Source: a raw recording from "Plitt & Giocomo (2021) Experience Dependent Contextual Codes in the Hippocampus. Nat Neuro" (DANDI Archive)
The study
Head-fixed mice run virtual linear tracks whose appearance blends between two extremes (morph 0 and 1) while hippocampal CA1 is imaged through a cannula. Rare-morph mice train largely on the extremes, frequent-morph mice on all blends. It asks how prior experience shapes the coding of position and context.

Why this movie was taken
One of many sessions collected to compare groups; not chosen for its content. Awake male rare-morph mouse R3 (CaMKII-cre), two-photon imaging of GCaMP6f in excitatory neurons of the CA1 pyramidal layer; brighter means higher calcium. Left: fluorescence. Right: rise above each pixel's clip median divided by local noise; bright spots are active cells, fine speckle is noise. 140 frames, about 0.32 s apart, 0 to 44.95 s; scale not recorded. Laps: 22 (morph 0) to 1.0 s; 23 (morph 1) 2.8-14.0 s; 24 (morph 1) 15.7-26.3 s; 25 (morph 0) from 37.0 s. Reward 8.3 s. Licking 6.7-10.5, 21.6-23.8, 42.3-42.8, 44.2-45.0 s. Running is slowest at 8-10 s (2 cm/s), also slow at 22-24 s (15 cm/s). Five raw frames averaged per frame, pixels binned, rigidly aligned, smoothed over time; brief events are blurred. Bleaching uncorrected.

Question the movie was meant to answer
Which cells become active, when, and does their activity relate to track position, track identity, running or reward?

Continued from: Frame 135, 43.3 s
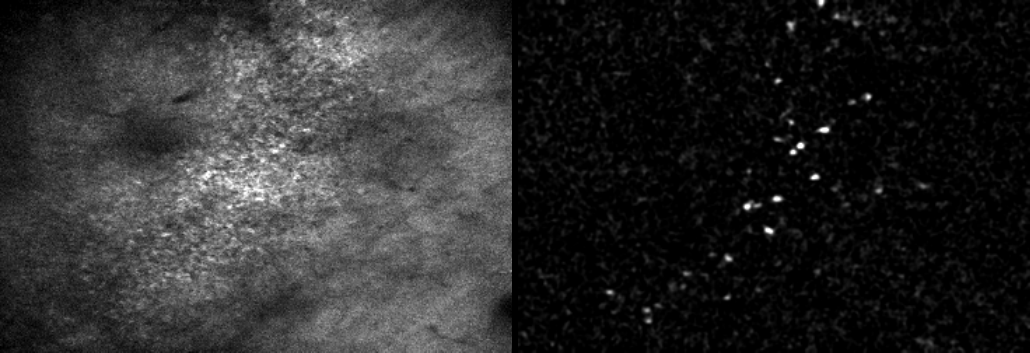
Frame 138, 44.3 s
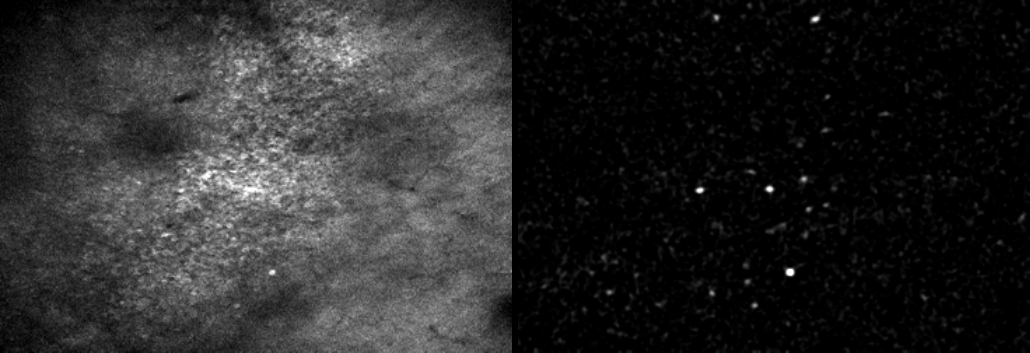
CA1 narrows from the scattered group at 43.3 s to about four strongly active pyramidal cells, with weaker ones around them, as licking resumes at 44.2 s. The fading is staggered: one member of the adjoining mid-band pair is nearly gone by 43.7 s and a far-flank cell by 44.0 s, while the pair's other member, an elongated upper cell and a lower-band cell weaken to traces by 44.3 s, as expected when firing ends and calcium decays.

New cells rise meanwhile. A near-flank cell appears at 43.7 s and peaks at 44.0 s, leading the licks, so position or anticipation fits it better. A round cell at the lower far edge of the band is barely present at 43.7 s, bright at 44.0 s and conspicuous in raw fluorescence by 44.3 s, probably a burst. A mid-band cell, faint at 44.0 s, is strong at 44.3 s. Both start too close to lick onset for their order to be settled, since smoothing blurs it.

The mouse is still well below its cruising speed, averaging about 30 cm/s at 42-44 s, so slowing remains a possible cause of this thinning along with position and licking. The fall holds when cells are judged against their immediate surroundings, so it is not only a dimmer background.

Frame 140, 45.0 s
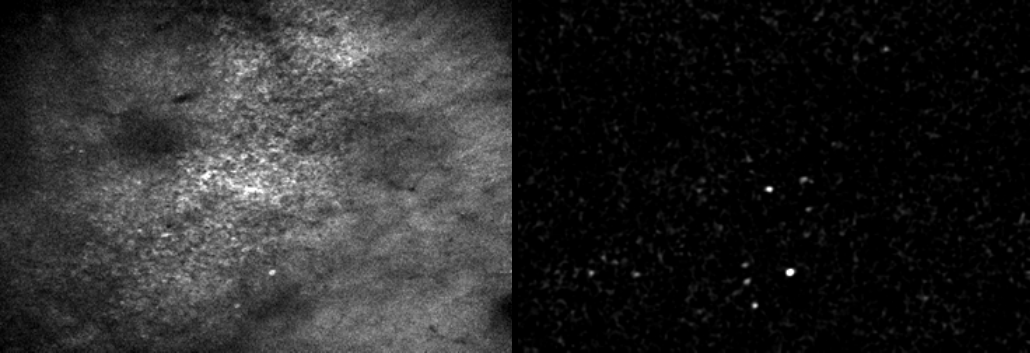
CA1 narrows further as licking continues in lap 25 (morph 0), leaving two strongly active pyramidal cells and a weaker lower-band group. The near-flank cell and the one near the top drop out within a single step, by 44.6 s, so their firing probably stopped shortly before. The round cell at the lower far edge and the mid-band cell stay bright to 45.0 s. The round cell has now been bright for about a second, which fits repeated spiking or slow decay from a large burst.

Three lower-band cells, faint at 44.3 s, strengthen modestly at 44.6 s; the upper two then dim while the lowest holds. Their rise falls within licking, but smoothing leaves the trigger unresolved.

Activity has now thinned around slowing and licking on both tracks, with and without reward, though less completely here: about ten cells remain above their surroundings, against two or three in laps 23 and 24. The thinning may be a shared behavioural state, but the cells are not shared. Those active here differ from those around licking in the morph 1 laps, and along this lap almost no cell repeats the sequence that laps 23 and 24 had in common. This favours track-specific maps, on the evidence of one partial morph 0 lap.

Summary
CA1 pyramidal cells take turns: small, scattered groups fire, GCaMP6f brightens with their calcium, then fades, usually within a second or two. The relay is organised. Lap 24 repeats lap 23 (both morph 1) cell by cell over the first 220 cm or so (2.9-6.8 s and 15.8-19.4 s), and lap 25 (morph 0) recruits almost entirely different cells (from 37.2 s, nearly twenty by 37.8 s). Laps 23 and 24 part company at about 240 cm, where the mouse had slowed, licked and been rewarded in lap 23 but was still running faster in lap 24, and realign only near the track's end (13.9, 26.2 s). Gaps have their own sequence, which recurs after all three lap ends. Activity thinned to near silence at 9.1-10.3 s, around reward and near-stopping, and at 23.0-23.9 s, slow but unrewarded. In lap 25 the mouse also slowed, less deeply; activity turned over (42.4-43.3 s, up to about 25 cells), then thinned to about ten cells, two of them strong, by 45.0 s. The long gap was sparse too (32.0-36.9 s), although the mouse ran at about 60 cm/s.

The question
Largely answered for position and track identity, within few laps. Of about 50 cells active early in lap 23, 32 return in lap 24, typically peaking within about 12 cm of the same place; only one joins lap 25 over the same stretch. The lap-start groups look alike in layout on the two tracks but are different cells. Because speeds matched, elapsed time fits the shared sequence as well as position. Lap order and the long gap before lap 25 are confounds, though in a clip from another mouse (R4) the early-track sequence survived a similar gap between two laps of blended and morph 1 tracks, while it changed from a morph 0 lap to a blended one. A clip from a third mouse (R2) showed weak repetition between some laps of one track, so same track does not guarantee the same cells.

Reward delivery is not needed for the quiet (lap 24) and clearly triggers no cell here, apart from one weak candidate at 8.4-8.7 s. Cells active before licking are almost all different from lap to lap, so most are not general lick-anticipation cells. Slowing, licking and position remain entangled in the thinning. Many laps at varied speeds, with cell traces plotted against position, time and speed, would separate them.

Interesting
First, the gap sequence. Five cells fire in all three gaps, mostly at similar delays after lap end, whether the lap was morph 0 or morph 1. One of them, which looked like a lap 23 start cell, fires again in the last gap with no lap starting. Elapsed time, distance run or self-motion could drive it. Cells returning later in the long gap (30 and 34 s) show it is not a pure clock. I am confident of the recurrence, not its cause. Test whether it stretches with running speed or time.

Second, a few cells may follow behaviour rather than place. One upper-band cell was active around slowing and licking in laps 23 and 24, at about 190-247 cm and then 320-340 cm. Another fired before licking in laps 24 and 25, on opposite tracks. In other work a subpopulation of CA1 cells fires relative to reward rather than to place (PMC12229899). Fairly confident of the matches; with two cells, chance is possible. Move the reward and ask whether they follow it.

Third, background brightness varies almost independently of cell activity. It was low at 9.4 s when the mouse was slow, but equally low at 38.8 s at about 55 cm/s, and near normal in the 23 s quiet, so slowing does not explain it. Image structure stayed constant, which argues against a focal shift. Shared neuropil signal or an instrumental change is possible; a static red marker would tell.

